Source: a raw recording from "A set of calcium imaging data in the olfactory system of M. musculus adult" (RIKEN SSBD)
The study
The collection is in vivo two-photon GCaMP imaging of sensory neurons, their axon terminals in glomeruli, and mitral/tufted cells, made to compare activity during nasal airflow and during odors at several dilutions.

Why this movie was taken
It is one of many recordings, not chosen for what it shows. It films the olfactory bulb of a living, tracheotomized mouse with GCaMP3 (brighter when calcium rises) in mitral/tufted cells, probably their dendrites in glomeruli (inferred). Odor: citral, 1:100 (from the file name). Artificial sniffing, one cycle per 0.6 s (inferred). Odor onset was not recorded; about 55 s is an estimate from sampled trials of the series, and the end is not given. Both panels show the same 509 x 509 µm field, 1.99 µm per pixel. Left: fluorescence, gray. Right: dF/F against the mean of 48-53 s; black no change, red +30%, yellow +80%, white +150% or more, blue -25%, cyan -50%. 88 frames, 0.429 s apart, 39.9-77.3 s of an 81 s recording. A 3-frame running mean and blurring soften fast or fine changes; motion and bleaching are uncorrected, detector offset is not subtracted, and single sniffs are not resolved (flicker or banding may be aliasing).

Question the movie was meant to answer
Does fluorescence in this field change around the citral presentation and, if so, where, when and in which direction?

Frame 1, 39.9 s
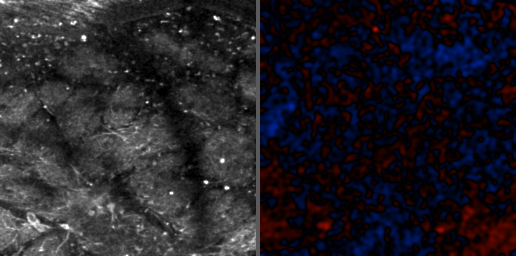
Mitral and tufted cells, the output neurons of the olfactory bulb, fill this field with GCaMP3-labelled dendrites. Their branches probably form the rounded, hazy patches, each the size of a glomerulus, where sensory axons expressing a single odorant receptor converge. The dark bands between patches are likely vessels and unlabelled cells, chiefly juxtaglomerular neurons. Thin bright processes cross the tissue, and at one lower edge a ring-shaped, nucleus-excluded profile looks like a tufted cell body. The compact bright specks could be autofluorescent deposits.

In the bulb generally, sensory axons release glutamate onto these dendrites, and depolarization lets in calcium that brightens GCaMP. Local interneurons restrain both the axon terminals and the dendrites, so an odor can excite some glomeruli and suppress others. Airflow alone can also drive sensory neurons mechanically, so artificial sniffing may already sustain a rhythmic baseline. Citral will test which glomeruli depart from it.

About 15 s before the estimated onset, the network appears to be at this baseline. Most dF/F is fine-grained noise, with weak, broader elevations near the two lower corners and slight deficits in a few upper and lateral patches. These could be spontaneous fluctuations, but slow drift or bleaching relative to the later reference would look similar.

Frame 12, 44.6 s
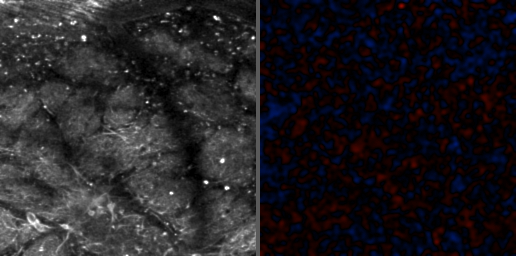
The mitral and tufted dendrites stay at their pre-odor baseline, which fluctuates weakly with no glomerulus showing a sustained rise or fall. The elongated glomerulus-sized patch beyond the broad dark band, low at the start, is slightly above reference at 40.8 s, again near 42.0 s and at 43.8 s, falling back each time. The tissue near the lower edge tends to swing the opposite way. All these swings stay within about 5%, apart from slightly larger differences at the very start.

These reversals weaken my earlier suggestion that one-way drift or bleaching caused the initial differences. The swings return about every 1.5 s, or 3.5 frames, which is the rhythm that a 0.6-s sniff would produce at this frame rate, so the cells are probably following sniff-locked calcium, sampled at a different phase in each frame and at different heights of the scan. Mitral and tufted cells do lock to sniffing without odor (PMC7378796). The opposite swings therefore need not mean that one glomerulus inhibits another. Spontaneous activity could also contribute. Any citral response must outlast or exceed this flicker.

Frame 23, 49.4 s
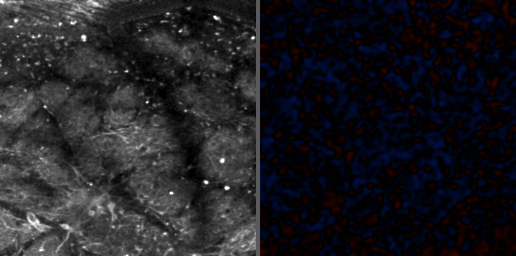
Mitral and tufted dendrites remain at their pre-odor baseline, with no glomerulus holding a rise or fall. The elongated glomerulus-sized patch beyond the dark band is slightly above reference around 46.3-46.8 s. It dips by about 5% at 47.6 s and is back near reference by 48.5 s. Swings of this size still follow the 1.5-s rhythm expected from sniff-locked calcium sampled at shifting phases. A dip this brief is no evidence of inhibition.

Around 47.2-47.6 s a compact bright profile, about 15 µm across, brightens by some 20-25% where a branching process meets the dark band beside the ring-shaped, probably tufted, cell body; it then nearly fades within a second. The tissue stays in register to a small fraction of a micron, so a spontaneous calcium transient in a small cell body or thick dendrite is likelier than movement.

The network looks quieter by 49.4 s, with a faint, diffuse deficit in places. Frames after 48 s help define the reference, so this flattening need not mean less activity.

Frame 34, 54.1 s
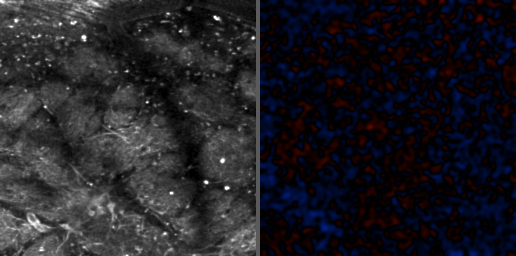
Mitral and tufted dendrites still show no glomerular response that could be credited to citral, as expected if the odor arrives near 55 s. The elongated patch beyond the dark band is slightly raised at 51.1 s, dips at 51.9 s and recovers. That dip comes about 4.3 s after the last one, close to three cycles of the 1.5-s rhythm, so it still fits sniff-locked calcium.

The compact profile beside the ring-shaped, probably tufted, cell body behaves differently. It brightens again, by a little under 10%, at 50.2 s, then stays slightly below reference from about 51.5 to 54.1 s. Calcium may be clearing after brief activity, with the earlier rise helping to inflate the reference.

By 54.1 s a weak deficit appears in parts of the neighbouring neuropil and along the opposite margin. It could be the start of suppression only if it persists; so far it is no stronger than the earlier flicker.

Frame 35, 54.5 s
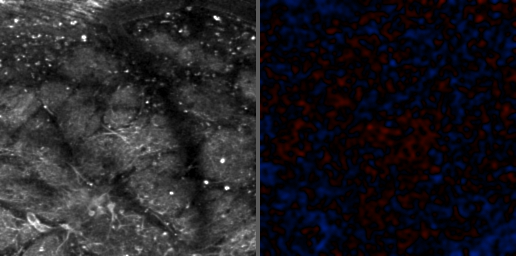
The mitral and tufted dendrites are still at baseline, with no response that can be told apart from their ongoing flicker. The glomerulus-sized neuropil crossed by thin bright processes, on the near side of the dark band, shifts from scattered weak rises to a broader, more continuous one, but it averages only about +2%, inside its pre-odor range. A rise that fills a patch is what shared sensory input to one glomerulus's dendritic tufts would produce, and the timing is close to the estimated citral onset, but a sniff-linked or spontaneous fluctuation explains it as well.

The weak deficits near the ring-shaped, probably tufted, cell body and at the opposite lower corner, a few percent deep, also stay within earlier flicker. Neighbouring averaged frames share data, so this is not evidence of sustained suppression. The other glomeruli stay at baseline.

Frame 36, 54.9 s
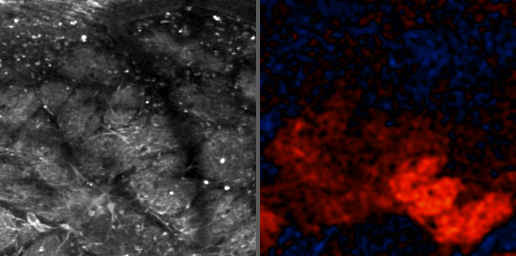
Mitral and tufted dendrites now respond clearly, most likely to citral given the timing. The strongest rise, about +30%, fills the glomerular neuropil on the near side of the dark band and a second area across it at the lower edge. Such territories fit sensory axons releasing glutamate onto dendritic tufts that share an input. A bright speck inside the first area barely changes, supporting calcium entry over a general brightness shift and fitting an inert autofluorescent deposit.

Several glomeruli farther from the band rise more weakly, perhaps through less sensitive receptors or a later start. The upper part of the field has not risen at all, as would happen if the first odor-laden sniff took effect partway through a scan, and the three-frame averaging may place the onset up to a frame early. The patch that hinted at a rise at 54.5 s is among the weaker ones, so it was not clearly the leader.

Neuropil around the ring-shaped cell rises slightly, by less than 10%, while the opposite lower corner stays a few percent low. Neuropil around the branched processes at the lower edge stays near reference, and upper glomeruli show only weak deficits, no proof of inhibition.

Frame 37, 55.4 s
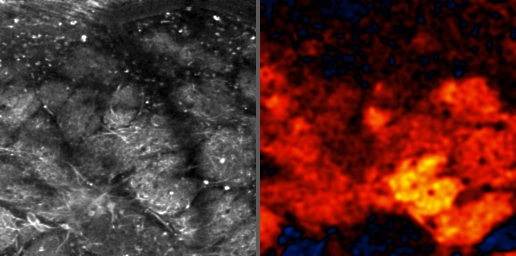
The citral response is spreading as more glomeruli join while the strongest keeps climbing. In the neuropil on the near side of the dark band, dendritic calcium signal roughly doubles to about +60-80%, while the co-leading area at the lower edge climbs less, from about +30% to +45%, so their time courses already differ.

Beyond the band, an upper patch and the rounded glomerulus below it go from near reference to about +30%. The rounded one shares scan lines with part of the leader, so scan order alone cannot explain its lag. Lower receptor sensitivity, or odor building up over the first sniffs, probably contributes.

Near the field's centre, one side of a rounded glomerulus brightens more than the rest, perhaps a subset of tufts or a neighbouring glomerulus. Bright specks again barely change, supporting calcium entry.

The weak upper deficits mostly vanish, so they were not lasting suppression. Neuropil around the branched processes stays near reference, neuropil around the ring-shaped cell is weakly raised, and the small deficit at the opposite lower corner remains inconclusive.

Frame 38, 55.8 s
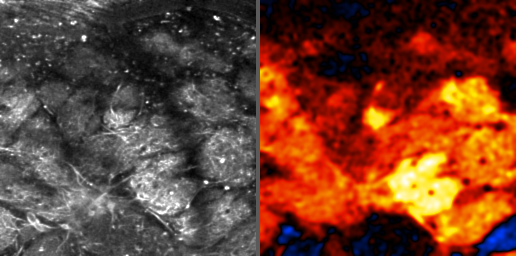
The citral response is still building in the mitral and tufted dendrites, and inhibition may now be shaping it. The leading glomerular neuropil climbs to roughly +110%, with cores higher still. The upper patch beyond the dark band doubles to about +70-80%, the rounded glomerulus below it reaches about +55-60%, and glomeruli away from the band rise to about +50%. Even the elongated glomerulus farther up gains about +20%. Continued glutamate release over successive sniffs, plus GCaMP3's slow kinetics, could produce this climb.

Near the centre, the compact responsive area reaches about +80-90%, while the rest of its rounded glomerulus rises only weakly. A thin process at that glomerulus's edge brightens with it, perhaps a dendrite of the same responding cells.

The lower corner beyond the co-leading area, a patch that is bright at baseline, dims by about 15%, with a sharp border against its excited neighbour. Interneurons driven by active neighbours may be reducing tonic calcium there, if the fall persists. Neuropil around the branched processes stays near reference.

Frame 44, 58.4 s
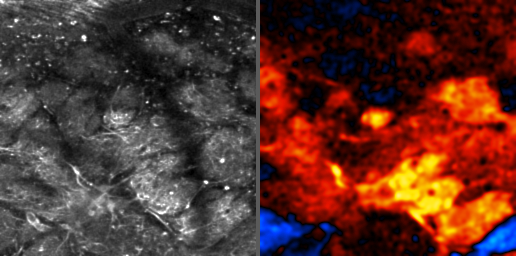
The citral response peaks near 56.2 s and then subsides unevenly, so excitation and inhibition now seem to balance differently in each glomerulus. The leading neuropil falls from about +125%, with cores near +150%, to roughly +75%, and the rounded glomerulus beyond the dark band returns to about +25%, while the co-leading area at the lower edge keeps most of its rise. The elongated glomerulus farther up peaks at only about +25% and eases to +15%. Receptor adaptation, synaptic depression or interneuron feedback could cause this; so could odor ending, as its offset is unknown.

A short process beside the branched dendrites brightens strongly by 56.2-56.7 s, after the leader, and stays high as nearby neuropil fades. It may be a dendrite with prolonged firing or slower calcium clearance. The thin process at the central glomerulus's edge instead falls from about +65% to below +10% while the compact area keeps about +60%, so they may not belong to the same cells.

The neuropil beside the ring-shaped cell flips from weakly raised to about -20% and stays low, and the opposite corner deepens to nearly -30%. The tissue stays in register, so lateral suppression is the likelier reading.

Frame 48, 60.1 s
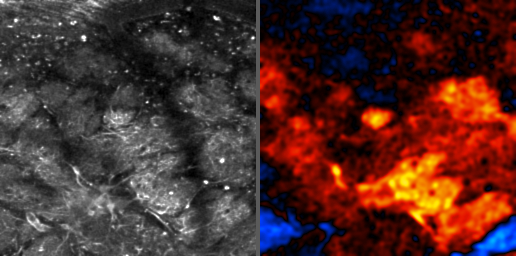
The citral response settles from its fast post-peak fall into a slow decline, with calcium still entering the mitral and tufted dendrites. The leading neuropil slips only from about +75% to +65%, and the compact area near the field's centre holds near +60%. A bare GCaMP3 decay would fall faster than this once calcium cleared, so the plateau suggests continued input or firing, although the odor's offset is unknown.

Weakly driven glomeruli on the side away from the dark band fade further, from about +30% to +20%, perhaps because modest input is more easily overcome by adaptation or interneuron inhibition. The thin process at the central glomerulus's edge, already nearly silent, does not recover while the compact area holds, which still suggests that they belong to different cells, though dendrites and tufts can clear calcium differently.

The two lower-corner deficits stay near -20% beside the ring-shaped cell and nearly -30% in the opposite corner, with sharp borders, and do not relax as excitation declines. The patches dim in place without moving, so lasting suppression of tonically active dendrites explains them better than tissue displacement.

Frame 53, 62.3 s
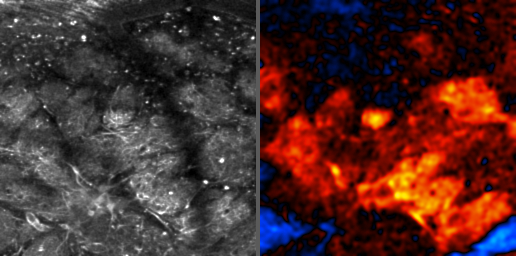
The citral-driven glomeruli are diverging rather than decaying together. Mitral and tufted dendrites away from the dark band stop fading and hold near +20-25%, so adaptation or inhibition has not silenced them. Small ripples of a few percent ride on this plateau about every 1.5 s, as sniff-locked calcium sampled at shifting phases would produce, so no renewed input is needed to explain them.

Meanwhile, calcium in the leading neuropil eases to about +50-55%, and the rounded glomerulus beyond the band fades from +20% to roughly +10%. The upper patch dips near 61.4 s within the same ripple and stays near +40%, and the compact central area holds. These different trends argue against a uniform brightness drift and suggest that input or inhibition differs between glomeruli. The short process beside the branched dendrites slowly dims, consistent with declining firing or calcium clearance.

Both lower-corner deficits remain unchanged, in keeping with lasting suppression.

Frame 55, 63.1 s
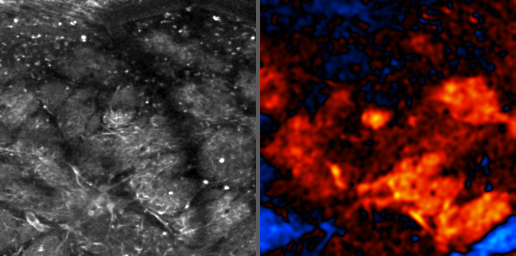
The citral response eases in most of the active glomeruli over these 0.8 s, but calcium stays well above baseline, so the mitral and tufted dendrites are probably still receiving input or firing. The leading neuropil slips from about +55% to +40-45%, while the co-leading area at the lower edge stays near +45%, so the two have converged. The leader's larger early peak may reflect stronger initial drive followed by more adaptation or feedback inhibition; these signals cannot separate the two.

The glomeruli away from the dark band ease from about +22% to +17%. Such a small step suits a trough of the 1.5-s sniff-linked ripple on top of a slow decline. The rounded glomerulus beyond the band nears baseline. The compact central area dims only slightly, and the short process beside the branched dendrites stays bright, so calcium is not clearing evenly across the network.

Both lower-corner deficits persist unchanged, consistent with continuing suppression while odor drive lasts.

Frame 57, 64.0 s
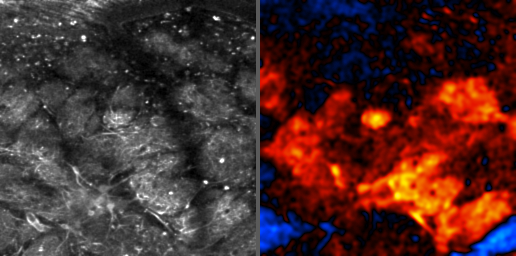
The mitral and tufted dendrites regain some calcium signal instead of continuing to decline, so the citral response persists, probably with renewed drive on each sniff. The leading neuropil climbs from about +40-45% to +55%, and the glomeruli away from the dark band return from about +17% to +21%. Part of the easing I described at 63.1 s was therefore a passing trough.

The upper patch beyond the band also rises, from about +36% to +41%, but peaks a frame earlier and is already slipping at 64.0 s. These swings belong to a ripple of about 1.5 s, the rhythm a 0.6-s sniff produces when sampled at this frame rate, and the upper patch's lead over tissue lower in the scan fits sampling at different phases. The small differences in timing therefore need not mean that one glomerulus inhibits another.

The compact central area and short process stay elevated, consistent with continuing input or firing. Both lower-corner deficits change little with the upswing, as lasting suppression would predict.

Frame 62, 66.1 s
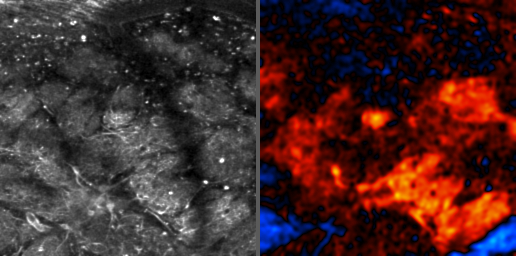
The citral response eases again in most active glomeruli, but the mitral and tufted dendrites keep calcium well above baseline, so input or firing probably continues. The glomeruli away from the dark band slip from about +21% to +16%, with a slight pause near 65.3 s. The leading neuropil slips from about +55% to +45%, and the upper patch and compact central area dim modestly, while the co-leading area at the lower edge stays near +45%.

The pause near 65.3 s falls one and a half seconds or less from the neighbouring swings, so sniff-linked ripple continues over a very slow decline, through gradual adaptation or feedback inhibition. Reduced receptor input is one candidate: habituation during a 30-s odor in other mice was mainly peripheral (PMC4585128). No abrupt collapse marks the odor ending.

Beside the ring-shaped cell, the compact bright profile and its branching process are also about 10-15% below reference, extending the deficit along one branch. The profile stays in place, so reduced calcium in that cell or dendrite is likely, although slow tissue drift of under a micron may sharpen the thin edges.

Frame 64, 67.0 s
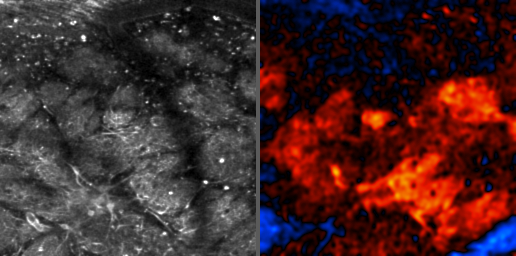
The citral response is weakening first in the co-leading dendrites while most other active glomeruli hold. The co-leading area at the lower edge, which had stayed near +45%, drops over two frames to below +30%. The leading neuropil is only a little lower, near +40%, and the upper patch and compact central area nearly hold. The mitral and tufted dendrites in the co-leading area may be losing input or meeting more inhibition.

Glomeruli away from the dark band stay near +15%, without a clear recovery, so activity is not being redistributed to them. The co-leading area does take part in the 1.5-s sniff-linked ripple, falling to about +40% in earlier troughs, but this fall goes deeper. It could be a deep trough, adaptation, or the first sign of odor drive ending in tissue scanned late in the frame; only the next frames can separate these.

The lower-corner deficits persist, easing only slightly from about -28% to -25% beyond the co-leading area.

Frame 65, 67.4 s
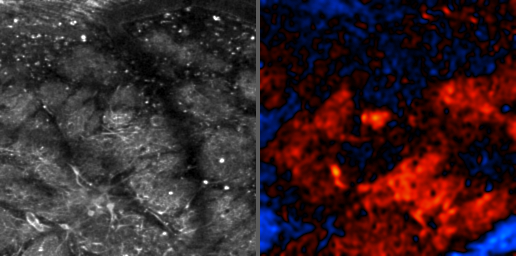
Drive to the mitral and tufted dendrites now seems to weaken across the network, and citral may be ending. In one 0.4-s step the leading neuropil falls from about +40% to below +30%, the upper patch from about +35% to +20%, and the glomeruli away from the dark band from about +15% to +6%. Glomeruli receiving different receptor inputs fall together, which suggests a shared cause such as less odor at the receptors. The drop is larger than the few-percent ripple linked to sniffing, though one averaged frame cannot exclude a fluctuation. The co-leading area's fall at 67.0 s may have been the first part of this one.

The rounded glomerulus beyond the band falls to reference, with parts slightly below it, perhaps through lingering inhibition. Weakly responsive upper tissue also dims a little, so a small baseline shift may contribute. The compact central area loses a smaller share of its signal, and the short process less still, as expected if calcium clears more slowly or firing persists there. Neuropil at the lower edge rises slightly, which argues against purely uniform dimming.

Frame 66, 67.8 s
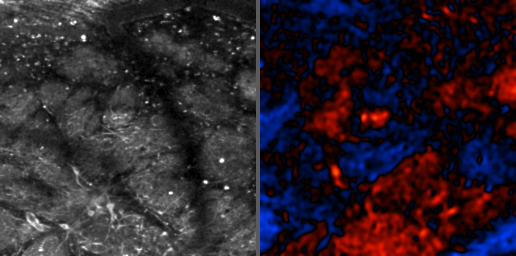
The citral drive is probably ending, and as excitation falls, other glomeruli become active. The leading neuropil loses well over half its remaining signal, from just under +30% to about +10%, and the upper patch beyond the dark band falls similarly. This second large step makes a passing fluctuation less likely and fits GCaMP3 decaying after input drops.

Meanwhile, neuropil around the branched processes at the lower edge, only a few percent above reference during the main response, rises to nearly +20%. A glomerulus at the far margin beyond the band reaches about +20%, and one in the upper field brightens weakly. Rebound or release from interneuron inhibition could produce such offset responses, though this needs to persist.

The lower corner beyond the co-leading area starts to recover, from about -24% to -16%, while the rounded glomerulus beyond the band and neuropil bordering the leader sink below reference, perhaps through lingering inhibition or reduced sniff-driven input. Opposite changes in neighbours, without matching movement of the tissue, argue against uniform dimming or a focus shift. The compact central area and short process still outlast the rest.

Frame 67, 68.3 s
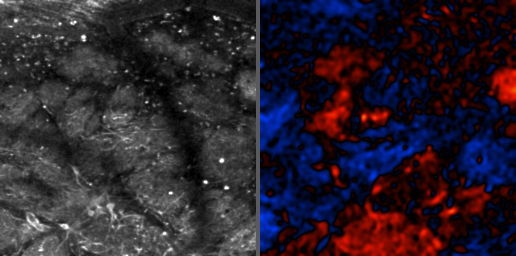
The excitatory citral response is nearly over in the leading glomerular neuropil, where dendritic calcium falls from about +10% to +5%. The upper patch beyond the dark band also approaches baseline. This third consecutive fall is smaller, as expected for GCaMP3 decaying after input drops.

The lower corner beyond the co-leading area, held below -20% since about 56.7 s, returns close to reference in this step. Recovery as its neighbours go quiet favours interneuron suppression being released. The deficit beside the ring-shaped cell shrinks too, from about -17% at 66.1 s to -8%: part of that neuropil recovers while the part nearest the field's edge stays low. The compact profile beside it, dim during the odor, now brightens to above +10%, as rebound or restored sniff-driven firing would predict.

Neuropil around the branched processes holds near +20%, while the far-margin and upper glomeruli strengthen slightly, supporting genuine offset responses. The rounded glomerulus and neuropil bordering the leader sink further, to about -10%, perhaps through lingering inhibition. The short process now dims clearly, consistent with delayed calcium clearance.

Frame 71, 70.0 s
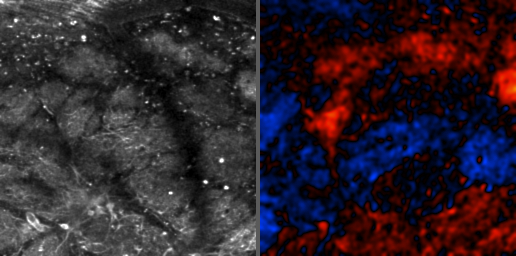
Citral-driven excitation has given way to a different set of active glomeruli, with mitral and tufted dendrites in several patches now showing late, offset-like calcium rises. The elongated glomerulus beyond the dark band, which had responded only weakly and briefly at odor onset, starts rising at 68.7 s, roughly a second after its far-margin neighbour. It holds about +20% from 69.1 to 70.0 s. The far-margin glomerulus holds near +30%, and a patch away from the band, already weakly raised during the odor, strengthens to about +20%. Rebound or release from interneuron inhibition could produce this staggering, though sniff-phase aliasing may add to it. Offset responses are known in juxtaglomerular cells of the mouse bulb (PMC3578271).

The earlier responders finish clearing: the leading neuropil is at reference, and the compact central area and short process have almost faded. The rounded glomerulus and neuropil bordering the leader stay low, perhaps through lingering inhibition.

The lower corner beyond the co-leading area now overshoots to about +10%, and the compact profile near the ring-shaped cell to nearly +20%, which fits rebound after suppression. The neuropil around the branched processes declines to about +10-15%, so its offset response was brief.

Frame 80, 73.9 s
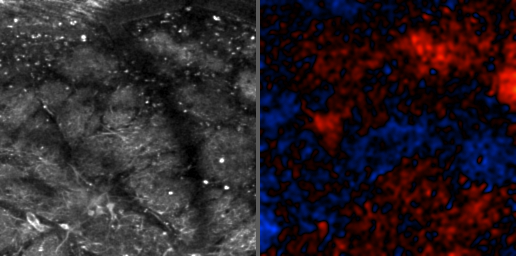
The network is relaxing slowly toward its pre-odor baseline, but a few glomeruli keep mitral and tufted calcium raised well after citral excitation has collapsed. The far-margin glomerulus beyond the dark band holds near +25-30%, and the elongated one beside it stays around +15-20%, with dips near 71.7 and 73.4 s that recover and suit the 1.5-s sniff-linked ripple. Elevation for several seconds outlasts GCaMP3 decay from a single burst, so these cells are probably still receiving input or firing, perhaps through rebound, altered sniff-driven drive or residual odor. The patch away from the band contracts and fades from about +20% to little over +10%, so offset activity is not equally durable.

The rounded glomerulus and the neuropil bordering the leader move gradually back toward reference while remaining below it, as waning inhibition would predict, though recovery from adaptation would look similar. The leading neuropil becomes weakly raised by about +5% late in the interval, possibly recovering sniff-driven input. Beside the ring-shaped cell only the neuropil nearest the field's edge stays low, near -10 to -15%, while the compact profile remains slightly raised, so suppression has not lifted everywhere at once.

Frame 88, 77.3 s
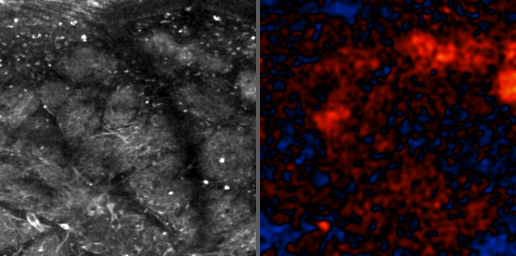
The mitral and tufted cells are largely back to fluctuating around baseline, except for the late-active glomeruli, which remain raised about 10 s after citral excitation collapsed. The far-margin glomerulus holds near +25% and edges up to about +33% at 77.3 s, and the elongated one is near +20%. Such persistence favours ongoing sniff-driven input, changed excitability or residual odor over one rebound burst.

Around 75.2-76.0 s, the leading neuropil and co-leading area sit only about 8-14% above reference while the elongated glomerulus eases to about +10%; by 77.3 s the elongated one has risen and the co-leading area has fallen back. This resembles the pre-odor opposite swings between upper and lower tissue, so sniff-locked calcium sampled at different scan heights is likelier than a renewed response.

The rounded glomerulus stays a little low through 76.0 s, then nears reference by 77.3 s, as does the neuropil bordering the leader. Waning inhibition fits, but the same swing may contribute.

The lower corner dips to about -8% in the last frame, close to its pre-odor flicker and far from the nearly -30% held during the odor, so it does not count as renewed suppression. Beside the ring-shaped cell the deficit has almost gone, and the compact profile brightens by about 25%, much as it did transiently before the odor.

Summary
In the olfactory bulb, sensory axons that share a receptor converge on a glomerulus and excite mitral and tufted dendrites, while interneurons restrain both partners. GCaMP3 brightens as dendritic calcium rises. Until 54.5 s the dendrites fluctuated by only a few percent, partly in a 1.5-s ripple, which is what a 0.6-s sniff becomes at this frame rate. From 54.9 s several glomeruli responded, first and most strongly the neuropil on the near side of the dark band and the co-leading area across it. Others joined by 55.4 s, while two lower-corner territories fell below reference by 56-57 s.

The leader peaked near +125%, with cores near +150%, at 56.2 s, then declined unevenly to about +40-45% by 67.0 s, as adaptation or feedback inhibition could produce. Excitation collapsed from 67.4 to 68.3 s, probably because citral ended, and the corner deficits lifted fully or in part. Some weak or silent glomeruli then became active. The far-margin and elongated glomeruli remained raised at 77.3 s, while the rounded glomerulus stayed slightly below reference until about 76 s. Most other tissue returned to baseline fluctuations.

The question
Yes: fluorescence changes in both directions. It rises in discrete glomerular territories at 54.9 s, peaks near 56.2 s, remains raised at 62.3 s and collapses around 67.4-68.3 s. Unresponsive neighbours and bright specks that barely change argue against uniform brightening. Late rises in other glomeruli are clear by 69-70 s and persist at 77.3 s.

It falls by about 20% beside the ring-shaped cell and nearly 30% in the opposite lower corner while excitation lasts (58.4-67.0 s). Drift of under a micron is too small to explain this. The rounded glomerulus dips by about 10% afterwards. A second citral trial of the same field (Citral_5) repeats the map of rises and falls, with onset and collapse within about half a second of this one, so the changes follow the trial schedule. Odor timing is still inferred, and neither trial is a blank-air control.

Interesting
1. The far-margin glomerulus gains only a few percent during citral and rises only as the main response collapses; the elongated one has a brief +25% onset response, fades, then rises again. Both stay raised for about 10 s in this trial. They could be released from inhibition or driven by residual odor. I am fairly sure of the timing, unsure of the cause. An odor sensor, varied odor duration and local GABA-receptor block would help.

2. The lower corners dim in place for as long as their neighbours are excited, and the one beyond the co-leading area then overshoots. I am confident of the decrease, less so that it is lateral inhibition, since sniff-driven sensory input could also fall. Imaging axon terminals in the same glomeruli would separate these.

3. Only a compact part of the central rounded glomerulus responds strongly and stays raised (62.3, 67.4 s). This could be a subset of tufts or a separate small glomerulus. I am confident of the restricted response, not its anatomy. Volume imaging with labelled sensory axons would distinguish them.

4. By 66 s the leader keeps about a third of its peak, while the co-leading area keeps over half. Receptor adaptation, synaptic depression or inhibition may differ between glomeruli. I am moderately confident, since indicator saturation could contribute. Imaging axon terminals and dendrites across citral dilutions would separate input from bulb processing.

